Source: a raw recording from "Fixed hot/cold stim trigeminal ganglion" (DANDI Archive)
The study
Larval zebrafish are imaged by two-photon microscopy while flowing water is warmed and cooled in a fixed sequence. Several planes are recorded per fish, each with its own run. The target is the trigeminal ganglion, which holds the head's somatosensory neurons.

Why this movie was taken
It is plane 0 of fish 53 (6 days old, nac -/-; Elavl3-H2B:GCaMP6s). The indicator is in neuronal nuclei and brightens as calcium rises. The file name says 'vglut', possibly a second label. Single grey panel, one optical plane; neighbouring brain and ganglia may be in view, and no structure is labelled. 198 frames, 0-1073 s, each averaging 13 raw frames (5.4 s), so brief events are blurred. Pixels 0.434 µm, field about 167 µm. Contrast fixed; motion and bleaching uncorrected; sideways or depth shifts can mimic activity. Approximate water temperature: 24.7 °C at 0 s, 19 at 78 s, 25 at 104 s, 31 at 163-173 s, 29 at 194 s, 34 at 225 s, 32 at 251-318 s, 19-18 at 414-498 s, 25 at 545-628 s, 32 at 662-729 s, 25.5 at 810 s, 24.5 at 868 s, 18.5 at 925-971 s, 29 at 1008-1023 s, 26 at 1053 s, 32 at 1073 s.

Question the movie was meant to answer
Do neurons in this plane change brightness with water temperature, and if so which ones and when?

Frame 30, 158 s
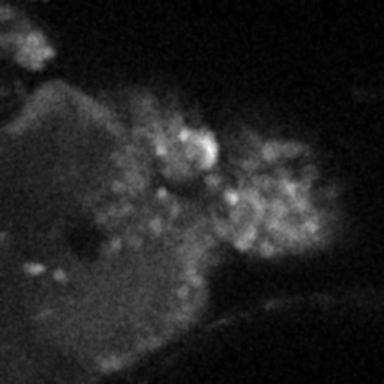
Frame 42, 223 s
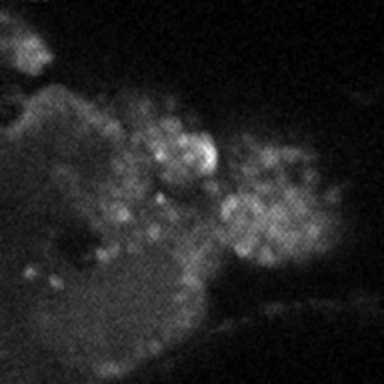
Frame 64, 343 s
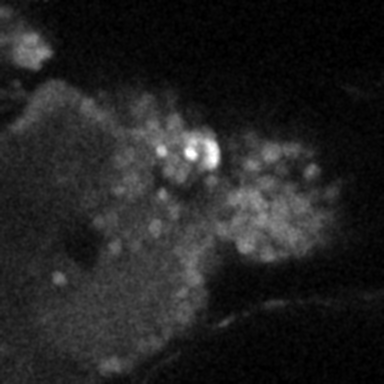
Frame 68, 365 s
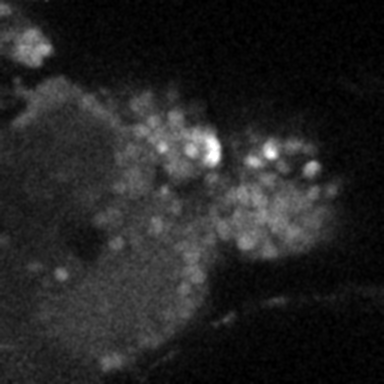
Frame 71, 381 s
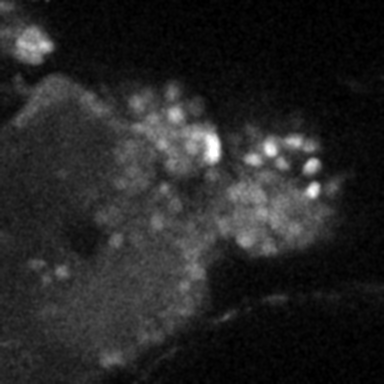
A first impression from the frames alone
A cold neuron may respond to a roughly 2 °C fall in hot water. Frames: the outer-edge site is not distinct at 223 s in about 34 °C water. At 245 s, after the fall to about 32 °C, a nucleus there and another at the margin's end are distinct, and the outer-edge one is fainter at 272-305 s. Its offset from the clump's brightest edge matches the cell active at 65 and 365 s. The notes treated this interval as having no cold response. Inference: if real, the cell reports a fall from recent temperature even in heat-stress water, which would be stronger evidence for relative coding than its onset during deep cooling. Caveats: frame 42 is degraded by motion, the tissue moves about 2 µm in the direction it takes in cold, and the later dip from 29 to 26 °C gave no clear response.

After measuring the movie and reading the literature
Cold neurons flicker on in hot water
In one larval zebrafish, 4 of 16 nerve cells that normally light up in cold water also brightened weakly when very warm water slipped from about 34 to 32 °C, but some cold-responsive cells in a second fish switched on in almost steady hot water, so the cause is unsettled and the small fall may not be what they report.

The experiments that would settle the cause, repeated small drops from flat holding temperatures with fast z-stacks, are not in this dataset. What follows is a confirmed event with an untested mechanism.

The first reader suspected that a cold-sensing neuron brightened when water in the heat-stress range cooled from 34 to 32 °C. The event is there. The nucleus at the margin's end rises from 0.12 to 0.28 between 234 and 245 s and is at baseline by 294 s; the outer-edge nucleus rises about 50% and fades over the next minute. Both occupy the positions of nuclei lit in deep cooling. In all, 4 of 16 cold cells rose by more than a fifth, against 1 of 85 nuclei without a cold response. The excess survives removal of shared brightness changes and displacement, and none of 61 warm windows without a fall showed the same selective pattern. Sideways motion, frame averaging and saturation do not explain the margin-end cell. For the slower, weaker cells a change of depth remains possible.

The interpretation is only partly supported. A later fall from 32.1 to 30.8 °C also recruited 4 of 16 cold cells and no controls. But 31 to 29 °C recruited none and 29 to 26 °C two, although both falls were at least as large and faster. In one plane of a second fish, 11 of 25 cold cells against 7 of 42 controls rose while the water sat almost flat at 30.4 °C, or 8 of 25 against 1 of 42 after drift correction. My preferred inference is that warming suppresses some cold cells and they recover once it stops, perhaps helped by a fall. It is no better than an even bet. Flat-hold recovery was weak in the main movie and not significant in three others, and some cold cells also rose during heating at 163 s (5 of 16 against 6 of 85), which favours heat-evoked activity. In other planes cells without a clear cold response became active after the 34 °C peak.

Three of five other movies contain at least one such cold cell, but enrichment over controls is marginal and depends on drift correction.

No source paper was found and the record reports no results. The nearest paper I opened shows mouse cool-sensitive C-fibres silenced by warming yet firing alike at 22 and 32 °C baselines (PMC7272120); mouse spinal cooling cells adapt too, but follow end temperature (PMC8374708). What is left as new is narrow: subsets of cold-responsive cells in two larval fish can be active in 30-32 °C water, for a reason these recordings cannot decide.

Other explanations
1. Cells signal a fall relative to recent temperature: 0.25. For: onset 14-20 s after the 34 °C peak; 32.1 to 30.8 °C recruits 4/16 v 0/85; none of 61 no-fall windows matches the pattern. Against: 0/16 and 2/16 at two larger or equal, faster falls; flat-hold onsets in 505.
2. Paradoxical or delayed heat-evoked activity, or arousal after the 34 °C peak: 0.2. For: the main event follows the hottest water; cold cells 5/16 v 6/85 at 163 s while heating, 6/16 v 4/85 at 228 s; in 464 several cells without a clear cold response rise at 240-260 s; a 505 cell with no cold response, (196,236), fires at 245-251 s. Against: in main 1/85 non-cold cells rose.
3. Spontaneous events by chance: 0.08. For: margin-end bump at 653 s during heating, outer-cell bump near 697 s (residual 0.069 each). Against: four cold cells together; 0 of 61 null windows.
4. Axial drift bringing cold cells into focus: 0.07 overall, higher for the weak, slow cells. For: one plane; image sharpness in 505 rose from about 0.021-0.024 to 0.03 across its hot hold, though bright cells themselves raise it. Against: sharp rise and decay of the margin-end cell, survival of regression, matched-displacement frames.

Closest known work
Nearest: PMC7272120 (opened; mouse forepaw afferents). Same: cool-sensitive C-fibres have ongoing activity suppressed by warming and fire similarly at 32 and 22 °C baselines, interpreted as adapting to background and encoding change. Different: mammal, spike recording, fast 10 °C steps. Left as new: only that subsets of cold-responsive larval-fish ganglion cells can be active in 30-32 °C water, in two fish, cause untested.
PMC8374708 (opened; mouse lamina I projection neurons). Cooling responses adapt to held temperature, but size is set mainly by end temperature, with most thresholds at 22-27 °C. Different: second-order cells, mostly lower thresholds; it argues against purely relative coding there.
PMC10301734 (not opened; abstract): TRPM8 thermoreceptors detect temperature drops.
PMC10624821 (not opened; abstract): Drosophila second-order thermosensory ON responses independent of absolute temperature.
No zebrafish trigeminal cold-cell paper was found.

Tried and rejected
- In-plane drift as the cause: tested by registration, regression and matched-displacement frames; rejected for the margin-end cell, less firmly for the others.
- Degraded frame 42 creating a false rise: rejected; clean earlier frames are also dim.
- Simple fall detector: not supported (0/16 at 31 to 29 °C, 2/16 at 29 to 26 °C).
- Population-wide replication: not established. In 463 significance is lost after regression, in 505 gained, in 506 absent. In 505 the later small fall is not selective (8/25 v 8/42, p = 0.25). The 31 to 29-type fall did recruit cold cells in fish 98 (505: 9/25 v 5/42, p = 0.03; 506: 12/23 v 4/22, p = 0.03), unlike main; in 506 many cells brighten together, perhaps focus.
- Raw-data handling: each frame averages 13 raw frames (5.4 s), which blurs onset and could smear motion, but cannot make a 2.4-fold rise lasting several frames in one nucleus. There is no z-projection, so axial shifts remain possible. The event is far below display saturation; contrast is fixed and the whole recording was used, so excerpting is not a cause.
- Limits: windows were chosen after seeing the event, no multiple-test correction, cells in one movie are not independent, and water temperature was interpolated, not measured at the fish.

